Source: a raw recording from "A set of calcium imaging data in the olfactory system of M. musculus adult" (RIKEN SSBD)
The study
In vivo two-photon GCaMP imaging of the adult mouse olfactory system (sensory neuron cell bodies, their axon terminals in glomeruli, and mitral/tufted cells), comparing activity during nasal airflow and during odors at several dilutions.

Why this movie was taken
It is one recording of many, apparently field of view 1, perhaps trial 8 (read from the file name). A living, tracheotomized mouse receives artificial sniffing, one cycle per 0.6 s (inferred), and valeraldehyde 1:100 (inferred from the label 'Var100') for 12 s. Onset near 55 s is inferred, not recorded, so the end would be near 67 s. GCaMP3 reports calcium in mitral/tufted cells, inferred to be dendrites in glomeruli. Both panels show the same 306 x 24 µm strip. Top: fluorescence (gray), lightly smoothed. Bottom: dF/F against the 48-53 s mean, 4 µm blur; black no change, red +30%, yellow +80%, white +150% or more, blue -25%, cyan -50%. 288 frames, 0.097 s apart, each the mean of 3 scans, cover 48.0-75.9 s of an 81 s recording. Motion and bleaching are uncorrected and detector offset is not subtracted, so drift or movement can appear as dF/F. No breathing trace is supplied.

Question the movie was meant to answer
Does mitral/tufted calcium change around the odor period, where in the strip, in which direction, and is any change related to the sniff cycle?

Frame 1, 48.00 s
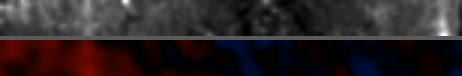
Mitral and tufted cells, the olfactory bulb's output neurons, are filmed here before odor, probably through their apical dendrite tufts in glomeruli. Each glomerulus collects axons from sensory neurons that mostly express one odorant receptor. Those axons release glutamate onto the tufts, while periglomerular and other local interneurons can inhibit both axons and tufts. Depolarization and spiking admit calcium, which GCaMP3 reports with a lag, smoothing fast events. In other work, sensory axons and many tufted cells follow the breathing cycle even without added odor (PMC7378796), so artificial sniffing every 0.6 s may impose a rhythm. Valeraldehyde will test which tufts are excited, suppressed or left unchanged on top of it.

The textured, brighter stretches at both ends of the strip are probably dendritic neuropil. The dimmer middle, with small rounded profiles, may be a border region containing unlabelled periglomerular cells. About a quarter of the strip, the neuropil at the end away from the brightest process, now sits slightly above its own pre-odor mean, about 8% on average and 15% at most, whereas the rest is near baseline with weak, patchy decreases. This regional rise could be one phase of an airflow-driven rhythm, or spontaneous input shared by neighbouring tufts. One frame cannot separate that from tissue movement or slow drift, nor show sniff locking.

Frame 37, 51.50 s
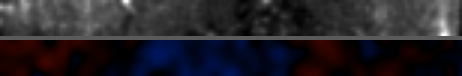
Before odor, the tufts in the end neuropil are already pulsing once per sniff. Over these six sniffs their calcium swings from about 6% above to 7% below its mean every 0.60 s, and the first frame and this one, about 3% above, catch different points near the top of that cycle. The neuropil nearest the brightest process carries at most a faint, roughly 1% rhythm in step with it, and the dim central region shows no clear rhythm, only weak flicker, slightly below its mean now. The processes and rounded profiles hold their places, and movement of the whole tissue would not pulse one territory alone.

The artificial sniff most likely drives this rhythm, since its period matches the stated cycle, although no breathing trace confirms it. Different glomeruli receive different receptor inputs, and in other work sensory axons and many tufted cells lock to the breathing cycle without added odor (PMC7378796). The pulsing glomerulus is therefore probably supplied by airflow-sensitive sensory neurons, whereas its neighbours receive little airflow drive. Odor responses must exceed this background.

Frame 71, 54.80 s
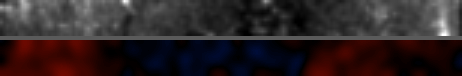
The tufts near the brightest process have just begun to gain calcium, joining the territory opposite, which has kept pulsing with the sniffs. Between 51.5 and 54.7 s that pulsing territory peaks every 0.6 s at about 5-11% above its mean and falls to between -8 and -2% in most troughs, so it is neither steadily raised nor steadily lowered before odor. At 54.8 s it stands about 7% above, within this airflow-driven range. The neuropil nearest the brightest process reaches about 5%, just beyond the few percent it showed earlier, while the central region stays near or slightly below its mean. Structures hold position, so lateral movement is an unlikely cause.

The pulsing territory would normally be near the foot of its cycle now, but its last trough stopped short, at about 4% above the mean. Sensory axons serving both territories may therefore be starting to release extra glutamate, as a stronger airflow cycle or the first odor could cause. The rise is still small, and odor onset near 55 s is only inferred. Whether it grows or persists over the next sniffs will help decide.

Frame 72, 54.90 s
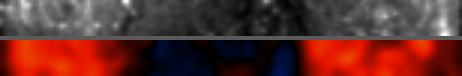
The tufts in both outer territories are now being strongly and synchronously excited, probably by the first valeraldehyde-laden inhalation. Within one 0.1 s frame, calcium climbs from about 5-8% to about 30% above the pre-odor mean on average, and locally more, across both neuropil regions. That far exceeds the earlier airflow-driven pulses, so the weak rise at 54.8 s now looks like the foot of this event. Both territories pass 10% at the same moment, 54.8 s, within the limits of the frame rate. The central region stays near or slightly below its mean, with no clear new suppression, and the brightest process rises much less than the neuropil beside it, about 12%.

Such steep, broad recruitment suits a volley of sensory-axon glutamate. In other work, external tufted cells excited by sensory axons pass that excitation on to mitral cells within the glomerulus (PMC6709216). Two separated territories rising together probably share an inhalation and receptors sensitive to this aldehyde. Sharper neuropil texture leaves room for a small focus shift, but the stable landmarks and spared center argue against movement alone.

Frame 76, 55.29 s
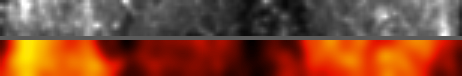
Tufts in the two outer territories have peaked at different times, and a third, central population is joining late. The neuropil nearer the brightest process climbs fastest, reaching about 60-80% above baseline by 55.1 s, then sags to roughly 45-60%. In the opposite territory, its outer part keeps gaining until about 55.2 s and holds near 80%, while the rest levels off and slips slightly. The early sag suggests glutamate drive is already waning there, probably as the inhalation ends or local inhibition engages; GCaMP3's slow decay would hide a sharper drop.

The central tissue stays slightly below its mean until 55.0 s, then reaches about 15-20% by 55.3 s. Because it rises while one neighbour falls, stray light from that side cannot explain it alone. It probably contains responsive dendrites receiving weaker or later input, so "border region" now looks too simple for most of it; the darkest gap remains near baseline. A slight focus change remains possible.

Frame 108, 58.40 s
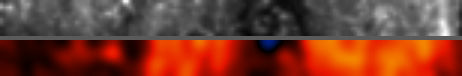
Valeraldehyde is presumably still flowing, and each sniff now drives a separate pulse of calcium, with the central tufts active in the pauses of their neighbours. The neuropil nearest the brightest process swings once every 0.6 s: its peaks reach about 85-90% at 55.7-56.3 s and ease to 78% by 58.1 s, while its troughs fall to about 45-57%. Its earlier sag was therefore the trough between two sniffs. The central tufts surge to about 53% at 56.0 s, half a cycle, or 0.3 s, after their neighbours, and keep that opposite timing as their peaks settle near 35%. In the opposite territory the peaks shrink sniff by sniff, from about 75% in its outer part to 33% by 58.0 s, with a trough near 5% at 58.4 s. Its inner edge instead gains until about 57.4 s.

Opposed rhythms in adjacent tissue cannot come from shared movement or stray light. In other work, glomeruli receive glutamate at different latencies after each inhalation, and adaptation over successive inhalations is common (PMC8059884). Late input could probably set the central timing, and adaptation or inhibition the opposite territory's decline. A small patch in the dark gap dips intermittently where a bright profile at the strip's edge is fading, so that tissue is probably slipping out of view.

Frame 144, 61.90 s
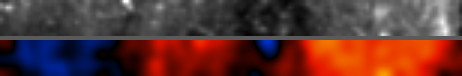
Valeraldehyde is presumably still present, and the tufts keep pulsing with every sniff while the opposite territory loses its odor-driven excess. The territory nearest the brightest process peaks at about 60-75% and falls to 32-45% in each 0.6 s cycle, both slowly declining, so its receptor input still follows every inhalation but adapts. The central tufts keep firing in the pauses, peaking near 30% until 60.2 s; their next pulse almost fails, and later ones reach only 17-22%. In the opposite territory the peaks shrink from about 27% at 58.6 s to 2% by 61.0 s, and the troughs deepen to about -9%, less along its inner edge. The present frame catches such a trough, so the territory is not held at that level: between troughs it returns to its mean.

The rhythm therefore survives on a lowered average. Adapted sensory neurons or presynaptic inhibition of their axons could remove part of the drive; in other work, suppressed mitral/tufted calcium nearly always accompanies reduced glutamate input (PMC8059884). Bleaching or a small focus shift could add to the loss. The dark-gap dip is now persistent, where the small bright profile at the strip's edge has dimmed, so it is probably structural.

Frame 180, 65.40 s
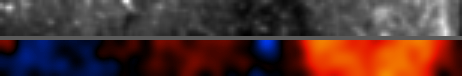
Under continued, presumed valeraldehyde flow, all three tuft populations go on following the sniffs, with slowly weakening drive. Those nearest the brightest process peak at about 60-64% near 62 s and 50% by 65.3 s, with troughs sliding from about 33 to 27%, so their excitation is sustained but adapting. The central tufts still pulse half a cycle later, with peaks of 16-26% and troughs near 4-11%. Their unusually weak pulse at 63.7 s and strong one at 65.0 s show that input varies from one sniff to the next, on top of the large swing within each sniff.

The opposite territory pulses too, from about its pre-odor mean at each peak to -9 to -12% in each trough, in step with the territory nearest the brightest process. Its swing is somewhat smaller than before odor and its average about 6% lower. This fits airflow-driven input continuing under adaptation or mild inhibition better than a silenced glomerulus. The troughs deepen only slightly, so continuous bleaching is a weak explanation. The opposed central timing rules out movement common to the whole strip as the source of the rhythm. The dark-gap dip persists without following the sniffs clearly, as expected of a structural change.

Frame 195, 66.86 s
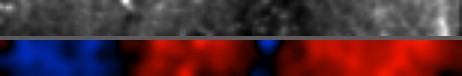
The tufts nearest the brightest process are in the falling phase of their sniff cycle while the central tufts fire their own, opposed pulse. The first group peaks at about 50% at 65.9 s and 52% at 66.5 s, with a trough of 28% between, and now stands near 23%, slightly below its usual trough. The central tufts fall to about 4% when their neighbour peaks and rise to 17% on average, more in patches, within the last 0.3 s. The same exchange has taken place in nearly every sniff of the preceding seconds.

This frame therefore shows respiration-timed drive still reaching both populations, with the central one delayed by about 0.3 s, probably through slower receptor input, conduction or local inhibition that delays its firing. A repeating exchange at the sniff period makes a one-time focus shift an unlikely source. The slightly deep trough might be the first sign of odor leaving, but only a missing next peak would show it. The opposite territory pulses with the first group and is also in its trough, near -12%; it shows no sustained recovery, and neither does the dark-gap dip.

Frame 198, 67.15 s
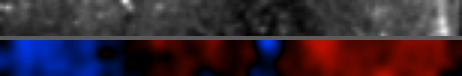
The tufts nearest the brightest process have missed a beat, the clearest sign so far that odor drive has ended. After twenty pulses at 0.6 s intervals since 54.9 s, the next peak was due near 67.1 s; instead their calcium slips steadily from about 23% to 14% above baseline, with the inner edge of the territory staying highest. Twenty sniffs span 12 s, matching the stated exposure, so sensory axons have probably lost the odor-driven part of their glutamate release as valeraldehyde cleared. GCaMP3's slow decay would spread the fall over several frames.

The central tufts complete their last delayed pulse, falling from about 17% at 66.9 s to 4% by 67.15 s, as they did in each earlier cycle, so no movement is needed to explain it. The opposite territory also lacks its expected peak and sinks slightly, to about -15% in its outer part and -8% in its inner part. Its airflow-driven input may be briefly reduced too, through receptor after-effects, lingering inhibition or a change in airflow. Neither this territory nor the dark gap shows post-odor recovery yet.

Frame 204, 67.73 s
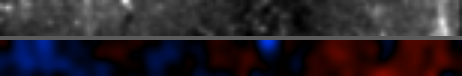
The territory opposite the brightest process is beginning to recover just as the formerly excited tufts lose most of their remaining calcium signal, as expected if valeraldehyde is clearing. The low territory stays near -15% in its outer part and -10% in its inner part until about 67.5 s, without its usual sniff pulses. Its inner half then rises, nearing the pre-odor mean by 67.7 s, while its outer part lifts only to about -9%. Airflow-driven glutamate release is probably returning, or local inhibition relaxing.

The tufts nearest the brightest process fade smoothly from about 14% to 6%, with no further pulse and a decay time of roughly half a second, consistent with GCaMP3 signal outlasting lost drive. The central tufts settle around baseline in mixed small patches, now close to noise and without their delayed pulse.

The two frames are about one sniff apart, and the rhythm is now nearly absent, so phase should not explain the change. Opposite trends argue against shared brightness drift. Still, a thin process sharpens within the recovering neuropil, so a focus shift may contribute. The gap dip persists, unlike the neighbouring recovery, which fits a local structural change there better than odor suppression.

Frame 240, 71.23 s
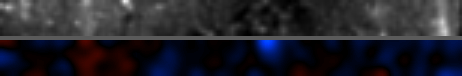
The territory opposite the brightest process regains both its calcium and its sniff rhythm, while the tufts that had been excited return to rest. Between 67.7 and 68.3 s its outer part climbs from about -9% to its pre-odor mean, and its inner part reaches roughly 10% by 68.5-68.9 s. Small pulses then reappear about every 0.6 s, with peaks near 69.1, 69.7, 70.4 and 70.9 s, at about half their pre-odor size. Airflow-driven glutamate release has therefore probably resumed, perhaps with mild rebound from inhibition. This reversal makes bleaching a poor explanation for the earlier low, although brief sharpening of small processes leaves room for focus change. The inner part stays modestly elevated, while the outer part slips back to patchy baseline by 71.2 s.

The tufts nearest the brightest process fall from about 6% to baseline by 68.5 s, then 1-3% below, consistent with GCaMP3 decay after odor drive ends. They show almost no rhythm without odor, as before it. The central tufts hover at or just under baseline, also without a clear pulse. So only the opposite territory follows plain airflow strongly. The gap dip alone fails to recover, favoring a structural cause.

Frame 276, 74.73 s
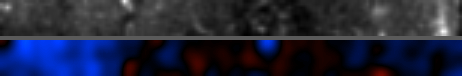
The tufts in the territory opposite the brightest process lose both their calcium and their sniff rhythm well after the presumed odor end, so their recovery was a transient episode. The inner half gives up its modest elevation by 71.8 s, and the last small pulses fade around the same time. The whole territory then slides over several sniffs, pausing near 73.0-73.6 s, to about 15-18% below its mean on average and nearly 25% in places, lower than its average during odor.

The loss stops sharply near the bent process at the territory's inner border, while neighbouring tufts stay within about 5% of baseline. That confinement argues against general bleaching and suggests a glomerulus-wide loss of drive. Because the airflow-locked pulses disappear together with the steady signal, the glomerulus has probably lost its airflow-driven glutamate, either because nasal airflow stopped or because its sensory axons or local inhibition shut that input off; without a breathing trace these cannot be separated. Sharp bright points persist, but a broad process inside the territory fades, so a local focus change cannot be excluded.

This silent low differs from the odor-period low, when the territory still pulsed up to its mean. The gap dip persists.

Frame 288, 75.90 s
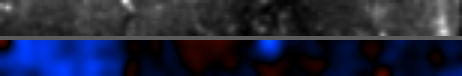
The tufts opposite the brightest process stay in their low-calcium state, about 15-20% below the pre-odor mean, while the central and formerly excited tufts remain within about 5% of baseline. These last two sniffs bring no modulation at 0.6 s above frame-to-frame flicker, although the same tufts swung by about 6% either side of their mean in every pre-odor sniff. GCaMP3 can report this rhythm, so the airflow-locked drive has truly weakened or stopped here.

The bent process and bright points hold their places and the loss still ends at that border, so this glomerulus has probably lost airflow input, by an end of nasal airflow or by silencing of its sensory axons or tufts; a lasting focus change remains possible. Other trials of this field show a similar late low, so it is not an accident of one recording. The gap dip also persists, probably for structural reasons.

Overall, the tufts nearest the brightest process give the clearest response, sniff-timed excitation that lasts about 12 s and fades around the presumed odor end. The opposite territory's initial excitation is also convincing, but its later odor-period suppression is modest: it kept pulsing near its mean, whereas the present low is deeper and silent.

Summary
Mitral and tufted cells probably receive receptor-specific glutamate here through apical tufts in glomeruli, while local interneurons can restrain both tufts and sensory axons. GCaMP3 reports the resulting calcium with a lag. Before odor, the territory opposite the brightest process pulsed about 6% above and below its mean every 0.60 s, matching the stated sniff cycle; the other tufts barely followed it.

Around the presumed valeraldehyde onset, both outer territories rose together (54.8-54.9 s), and the central tufts followed by 55.3 s. All then pulsed with each sniff. Tufts nearest the brightest process gave twenty pulses, peaking near 88% at 56.3 s and 50% by 65.3 s, missed the next beat near 67.1 s and reached baseline by 68.5 s. Central tufts pulsed half a cycle later, peaking at 53% (56.0 s) and 12-17% by the end. In the opposite territory, peaks of up to 75% shrank to the pre-odor mean by about 61 s, with troughs near -10%. After odor it paused, recovered its mean and a weaker rhythm by 68.5-69 s, then fell silent, 15-20% below its mean, from about 73 s.

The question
The movie answers most of it. Calcium clearly increases around the inferred odor period in both outer territories (54.9 s) and, more weakly and later, in the center (55.3 s). The increase lasts nearest the brightest process (65.4 s) and fades near the inferred offset (67.73 s). Three other trials of this field repeat the pattern.

The change is related to the sniff cycle. Outer territories pulse together every 0.60 s, and the center pulses about 0.3 s out of step, which movement, bleaching or stray light cannot produce. Without a breathing trace, the inhalation phase of each pulse remains unknown.

Suppression is not settled. The opposite territory's average fell about 6% below its pre-odor mean late in the odor, but it still pulsed, and this low ranged from about 0 to 11% between trials. The deeper late low (75.90 s) followed the odor and also lacked the rhythm, so it may reflect lost airflow drive. Odor timing is inferred, and none of the movies compared is odor-free.

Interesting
1. Two territories start together, but one loses its odor excitation within about 5 s while the other persists with slow decline. In other work, mitral/tufted adaptation and suppression largely mirror glutamate input (PMC8059884), so receptor adaptation or presynaptic inhibition is likelier than inhibition of the tufts alone. I am confident of the divergence, not its cause. Sensory-axon or glutamate imaging beside tuft imaging, and local GABA-receptor block, would help.

2. The opposite territory follows plain airflow, then loses rhythm and steady calcium together about 4-5 s after odor. Airflow may have stopped, or this input may have been silenced. I am confident of the loss, not its cause. A recorded airflow trace, with airflow switched on and off without odor, plus a calcium-insensitive red marker, would test it.

3. Central tufts fire in the pauses of their neighbours in nearly every odor sniff. Slower sensory input, or inhibition that delays firing, could set this phase. In other work, tufted and mitral cells prefer different sniff phases (PMC7378796). I am confident of the opposed timing and unsure of the mechanism. Changing sniff rate and odor concentration, with sparse labelling of single tufts, would show whether the delay is a fixed time or a fixed phase.

